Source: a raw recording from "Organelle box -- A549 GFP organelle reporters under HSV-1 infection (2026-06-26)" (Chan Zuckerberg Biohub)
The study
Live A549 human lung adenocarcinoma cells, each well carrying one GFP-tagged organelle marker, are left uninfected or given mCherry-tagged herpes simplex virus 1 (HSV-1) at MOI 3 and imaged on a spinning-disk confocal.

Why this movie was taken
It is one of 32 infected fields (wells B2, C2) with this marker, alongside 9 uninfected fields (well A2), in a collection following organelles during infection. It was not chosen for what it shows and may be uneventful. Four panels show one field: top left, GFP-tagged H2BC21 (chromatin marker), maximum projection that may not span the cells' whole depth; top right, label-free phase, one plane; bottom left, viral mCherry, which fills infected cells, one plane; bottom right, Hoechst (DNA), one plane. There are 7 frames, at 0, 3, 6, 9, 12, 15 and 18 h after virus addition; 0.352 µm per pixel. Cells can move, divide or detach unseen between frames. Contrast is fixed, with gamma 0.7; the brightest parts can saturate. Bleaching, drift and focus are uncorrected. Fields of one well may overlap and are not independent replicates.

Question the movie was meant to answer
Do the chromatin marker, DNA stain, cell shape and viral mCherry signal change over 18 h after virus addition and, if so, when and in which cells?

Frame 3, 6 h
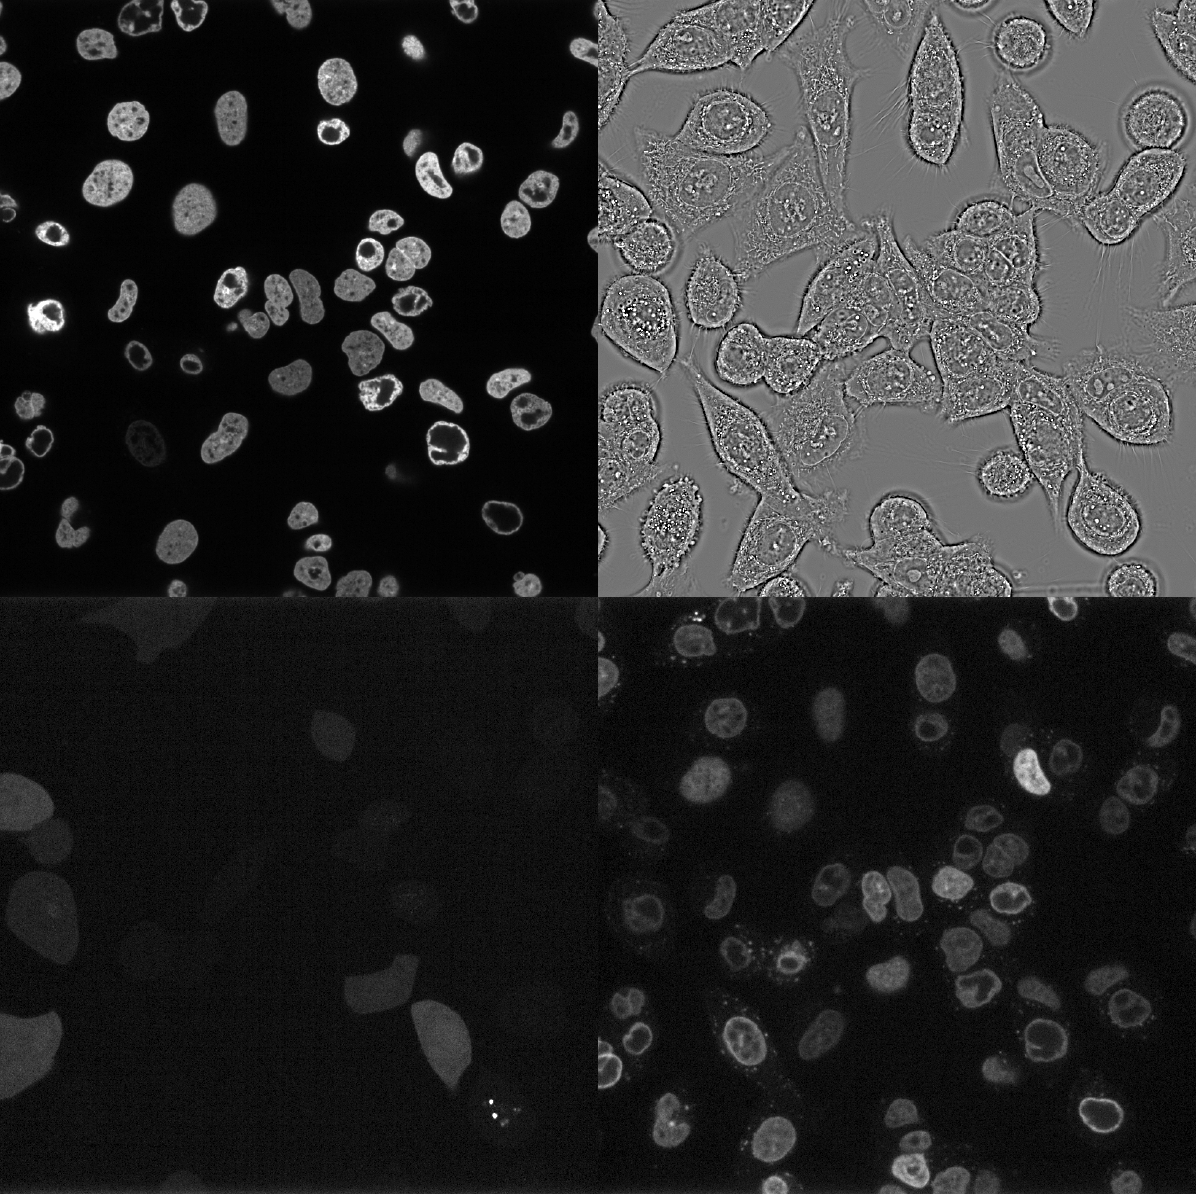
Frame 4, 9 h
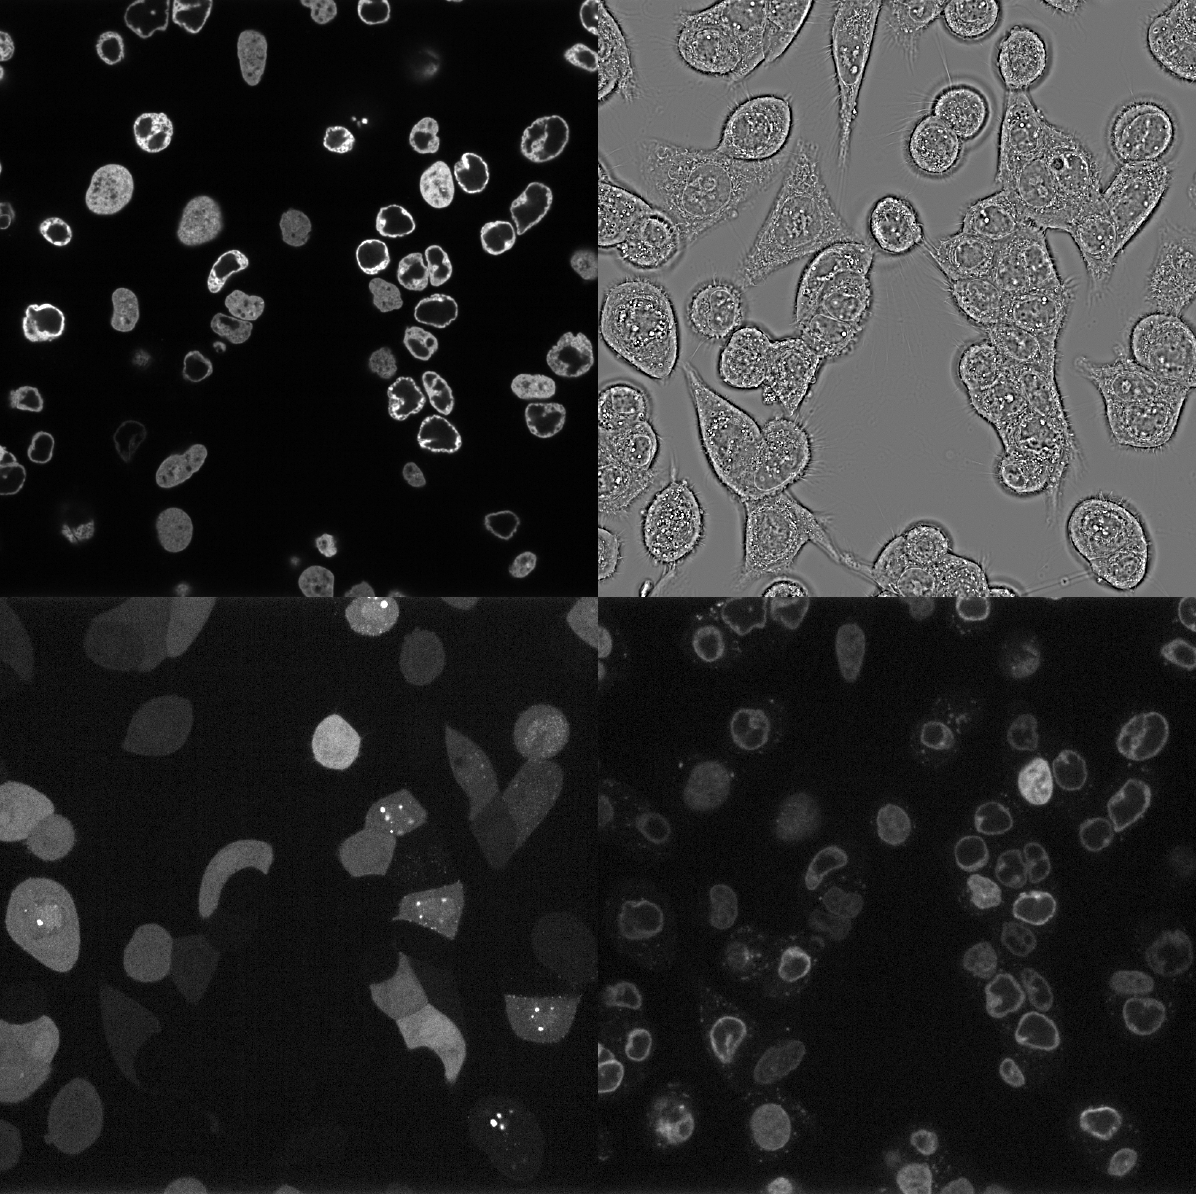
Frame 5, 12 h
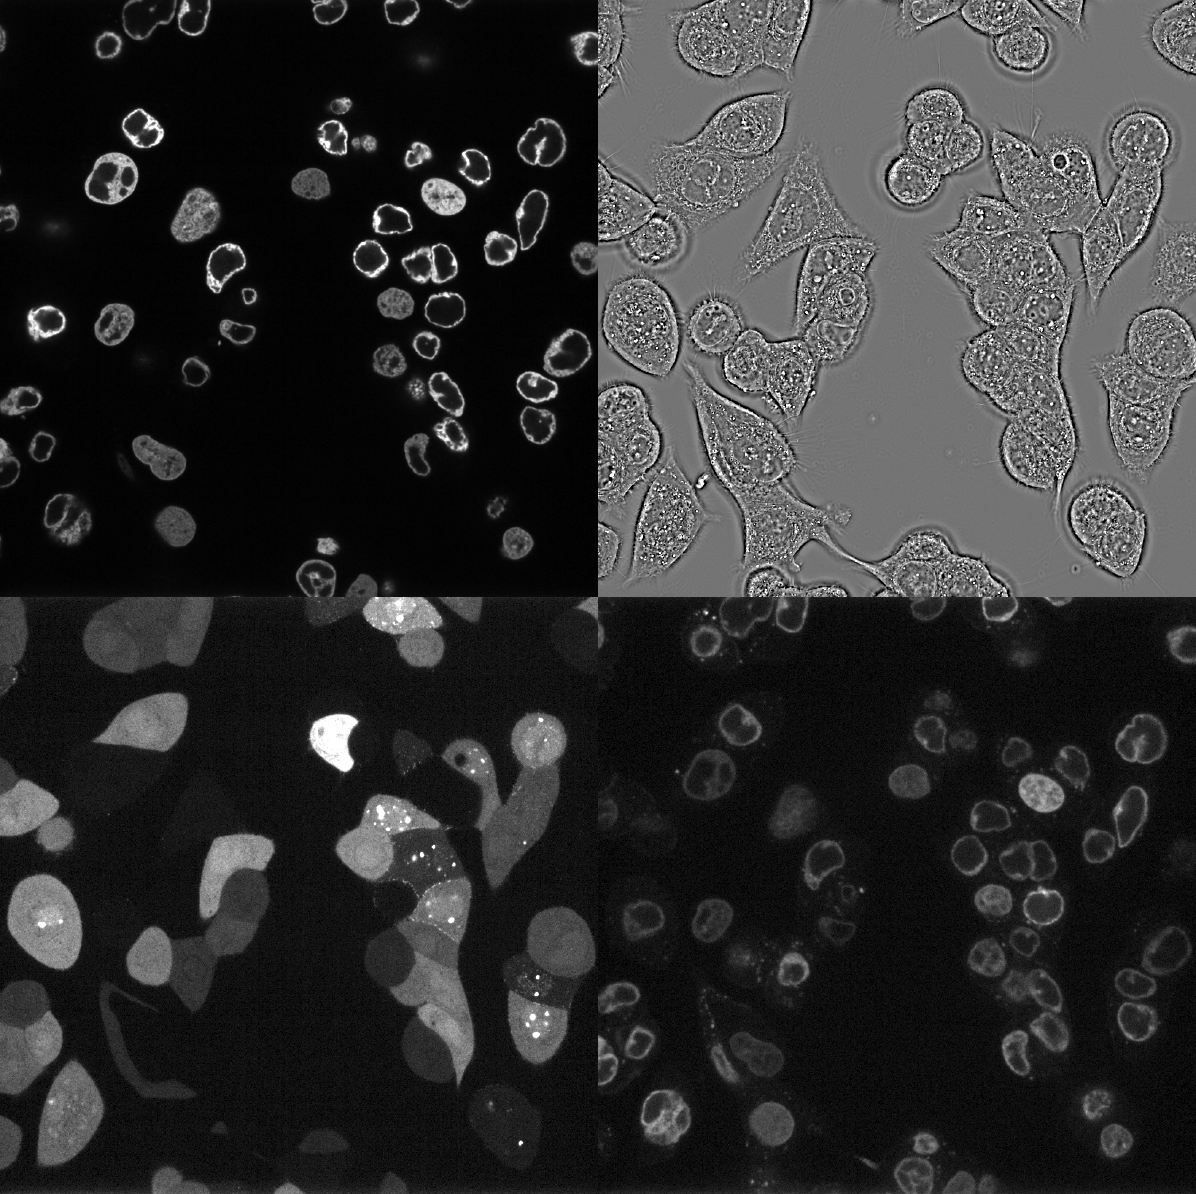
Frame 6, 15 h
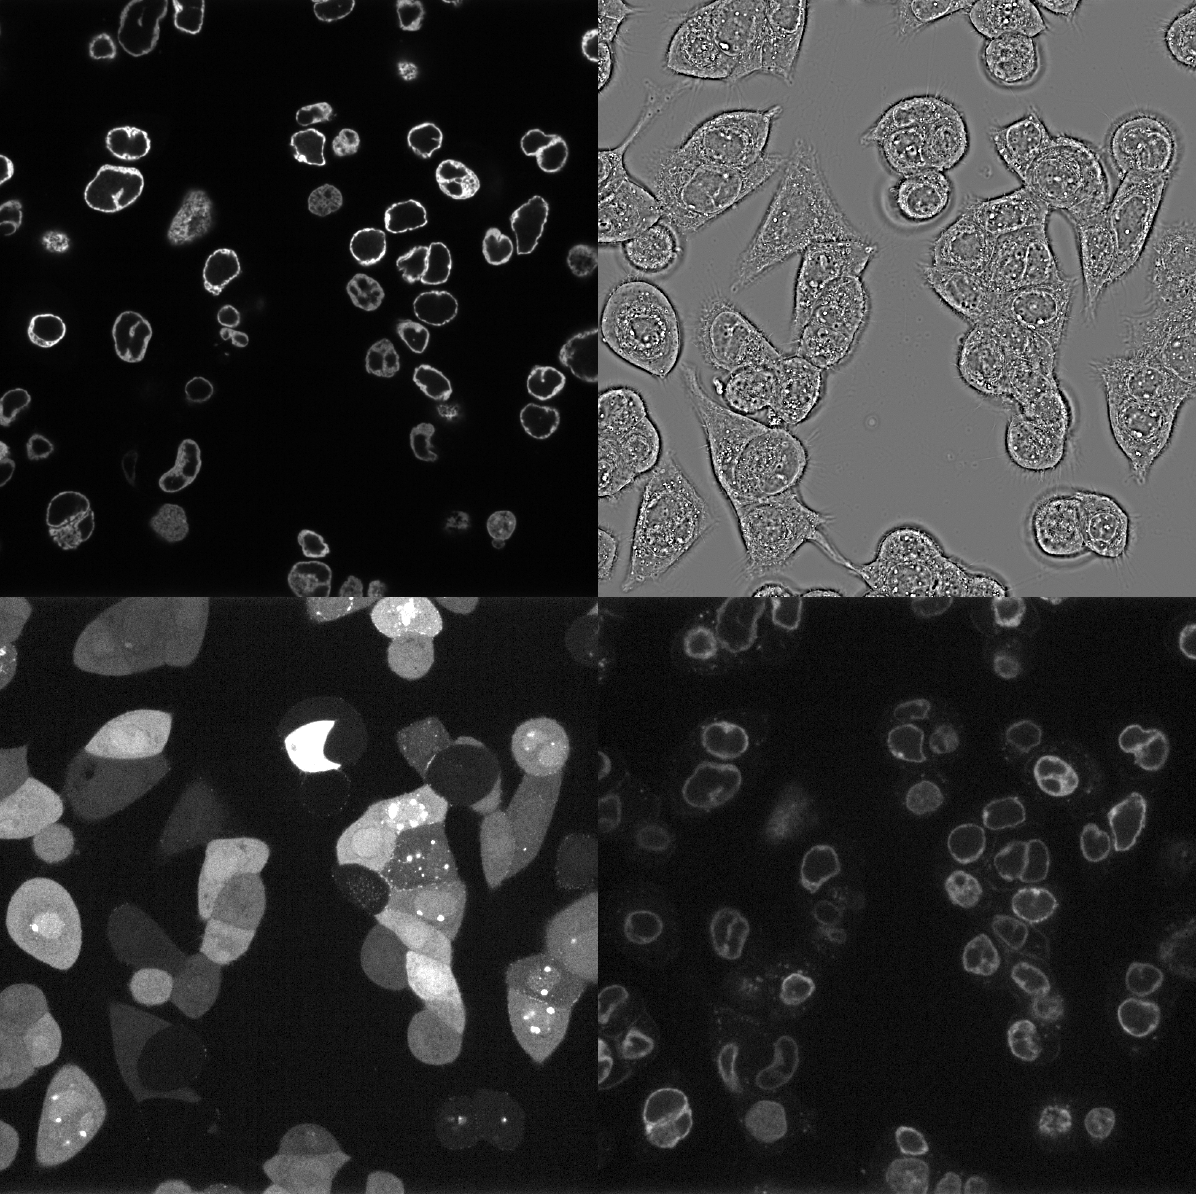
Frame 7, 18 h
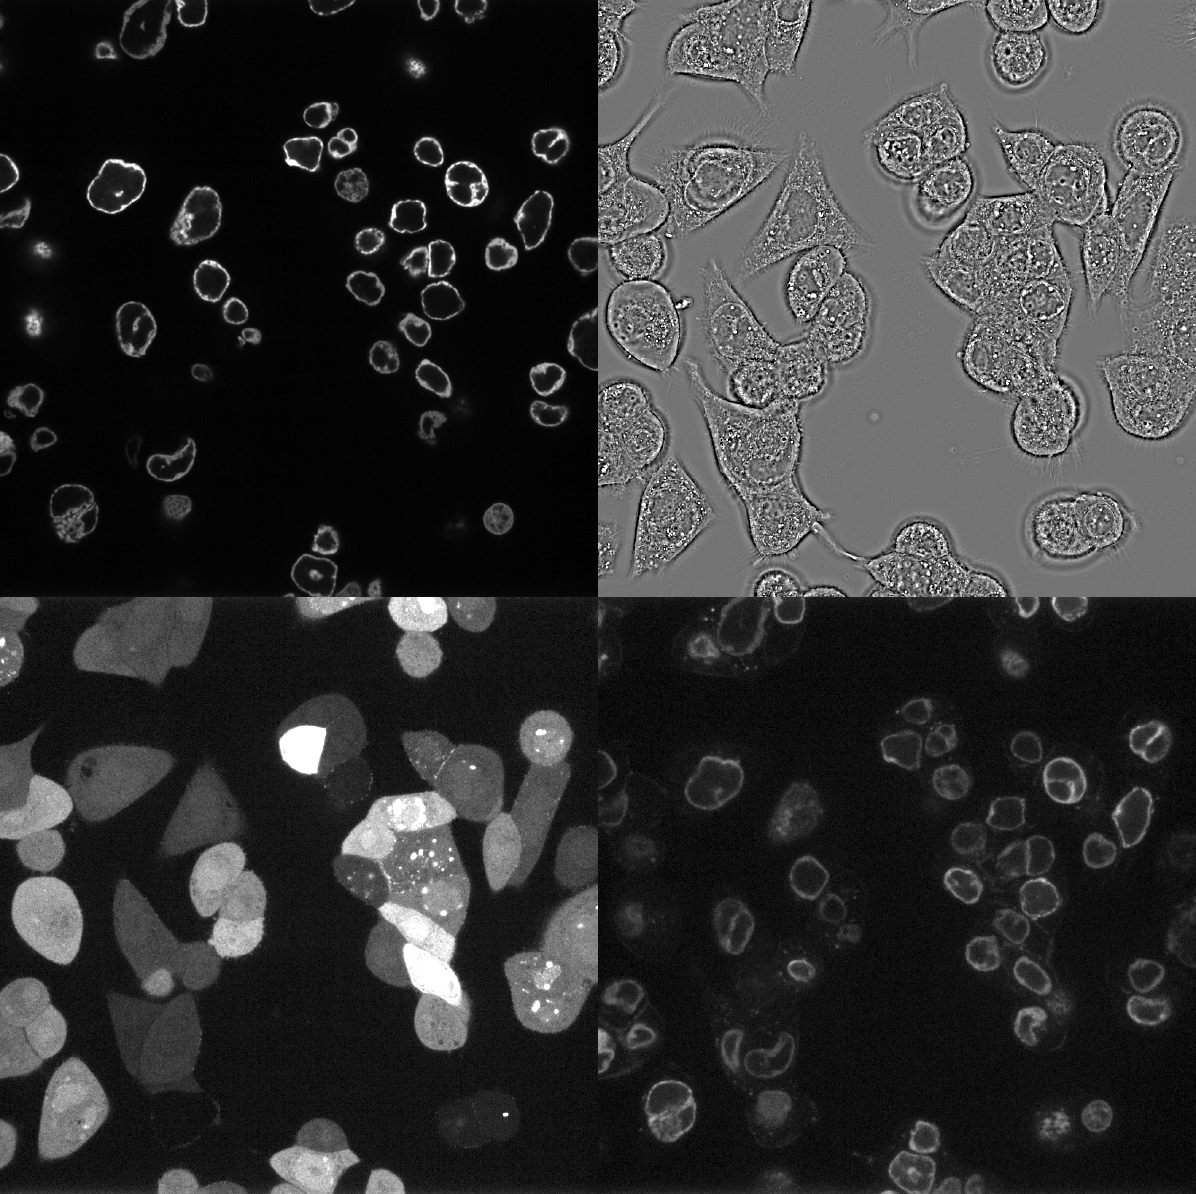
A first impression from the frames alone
MCherry puncta appear at borders, then as specks inside, before diffuse mCherry, apparently in two adjacent cells about 3 h apart. Seen: at 12 h puncta outline a dark cell beside infected neighbours. At 15 h that cell holds many fine specks with little diffuse signal, and by 18 h it has diffuse mCherry and fewer, larger specks. The touching cell looks dark and finely specked at 9 h, then has diffuse signal with large puncta at 12 h. Established: HSV-1 can spread across cell contacts, and cells take up neighbour-derived material. Inference: the specks may be virus-laden or mCherry-laden material received from neighbours before the cell's own expression, making this a visible local relay. Early accumulation of the cell's own viral products, or overlap with neighbours, would look similar.

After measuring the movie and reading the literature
Late mCherry specks mostly sit over infected nuclei
In most of the dim herpes-infected cells where red specks could be counted, the specks lie over the cell's own nucleus, whose chromatin is usually already displaced, so they look more like the cell's own viral products than cargo from a neighbour, while red dots on cell edges may be neighbours' virus but did not reliably foretell infection.

Limits first. Direct registration of mCherry to the chromatin channel was inconclusive, same-plane Hoechst gave only a trend (12 of 16 tracks, p=0.07), contact could be tested only by a weak proxy, and cause cannot be tested at 3 h frames.

The sequence is partly there. In the late cell, dots bead the outline at 12 h while its nucleus is filled and nearly dark. At 15 h there are 22 specks over the nucleus and 13 around it in the loose count (11 and 0 in the strict one), and at 18 h six larger nuclear foci. The touching cell goes from fine to coarse specks between 9 and 12 h without an earlier border-dot stage. Border dots first is therefore 1 of 2 cells, and dim diffuse mCherry accompanies the specks in both.

The first reader missed where the specks lie. Across four infected fields, 18 of 23 speck-bearing dim tracks are denser over the nucleus than around it, and 5 are not. Of 17 tracks with three or more nuclear specks, 16 already have altered chromatin, against 3-4% of control nuclei, and in 15 of 16 the specks sit in chromatin-poor places. Chromatin displacement is an established sign of a cell's own productive infection. The simplest reading is viral material gathering in the cell's own nucleus. Assembly sites, replication compartments and tag-driven aggregates cannot be told apart, because the construct is unnamed.

This applies only to the speck-bearing tracks counted: most dim cell-frames (295 of 315) lack three strict nuclear specks. A looser detector gave a marginal result (48 of 82, p=0.06). Projection could contribute: GFP is a maximum projection and mCherry one plane, so specks above or below a nucleus may look nuclear. The first reader's own refutation test, isolated cells, was barely met: one cell looks free-standing when specked, and the distance proxy shows no contact effect but has little power.

The edge dots are well above noise (91 against a control maximum of 34) and also occupy a free edge. They may be neighbours' virus. They did not reliably foretell infection: of three outlined cells with filled nuclei, one gained foci, one stayed filled and dark to 18 h, and one was not clearly infected. Another edge-dotted cell was already infected. All cells met virus at 0 h, so slow primary infection remains open.

Both parts are in print: transfer of HSV-1 particles followed by nuclear capsid signal about 4 h later (PMC10883806), and grainy then aggregated nuclear capsid protein over 4-12 h (PMC3432071). What remains is one suggestive case in a different cell line.

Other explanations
Specks are neighbour cargo taken up before own expression: for, edge dots precede specks in one cell, and contact was not properly excluded; against, nuclear position in 18 of 23 tracks and altered chromatin in 16 of 17. No contact enrichment was found with a distance proxy (strict count within 10 µm of a brighter region 9 of 170, further away 11 of 145, p=0.49), but this test is weak. About 12%.

Overlapping neighbour, or cytoplasmic specks above or below the nucleus: GFP is a maximum projection and mCherry one plane, so this could inflate 'nuclear' counts; the same-plane Hoechst test is only suggestive. About 7%.

Noise: about 1%.

Edge dots are the neighbours' own membrane or retraction fibres: about 25%; dots also on a free edge argue against for the late cell. Edge dots made by the outlined cell itself: about 25%. Another edge-dotted cell (main 182,468 at 15 h) already had a hollow nucleus, so edge dots can coincide with own infection.

Late cell infected by the original inoculum but slow: cannot be excluded; all cells met virus at 0 h.

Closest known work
Nearest: PMC10883806 (Bergeman 2024, passages opened). Live HSV-1 mRFP-VP26/gM-pHluorin: particles accumulate at the periphery and contacts; a bolus passes to an uninfected cell at about 14 h and mRFP-VP26 appears in its nucleus about 4 h later (Fig. 10B caption and text). Same: edge dots on a dark cell, then nuclear signal, beside infected neighbours. Differs: Vero cells, known capsid tag, 60 s frames, transfer actually seen. Here: A549, unnamed mCherry virus, 3 h frames, transfer not seen. Left as new: nothing beyond the cell type and whether outlined cells are next to be infected, which 1 of 3 cells supports.

PMC3432071 (Nagel 2012, passages opened): nuclear VP26 as single, grainy and aggregate over 4-12 h; GFPVP26 aggregates in 25% of nuclei at 6 h and 70% at 10 h. Same: fine nuclear specks and large aggregates in the same hours. Differs: fixed Vero cells, known tag.

Openings only: PMC5671993 (onset varies by more than 3 h between cells), PMC7503644 and PMC8704881, on sorting to junctions.

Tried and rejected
- Loose detector: 48 of 82 cell-frames nucleus-dense, p=0.06; counts steep borders.
- Strict detector: 21 of 29 cell-frames, p=0.002, but repeats cells over frames; redone per track, 18 of 23, p=0.011. Tracks in one field are still not fully independent.
- mCherry-GFP registration: inconclusive.
- Same-plane Hoechst depletion: 12 of 16, p=0.07.
- Contact proxies: loose p=0.61, 0.70, 0.69 and strict p=0.49, 0.49, 1.0 at 5, 10, 15 µm. Dark cells could not be outlined, so contact with dim or dark cells is missed.
- Automatic edge-dot census: failed its positive control, as it missed the late cell at 12 h, and found dots on already infected cells and near neighbours' edges. Not used for rates; fates were read by eye.
- My earlier 'well-separated cells do it too' is narrowed: other4 (205,335) touches a dark cell in phase; only other2 (325,155) looks free-standing at 12 h, and its earlier contacts are unknown.

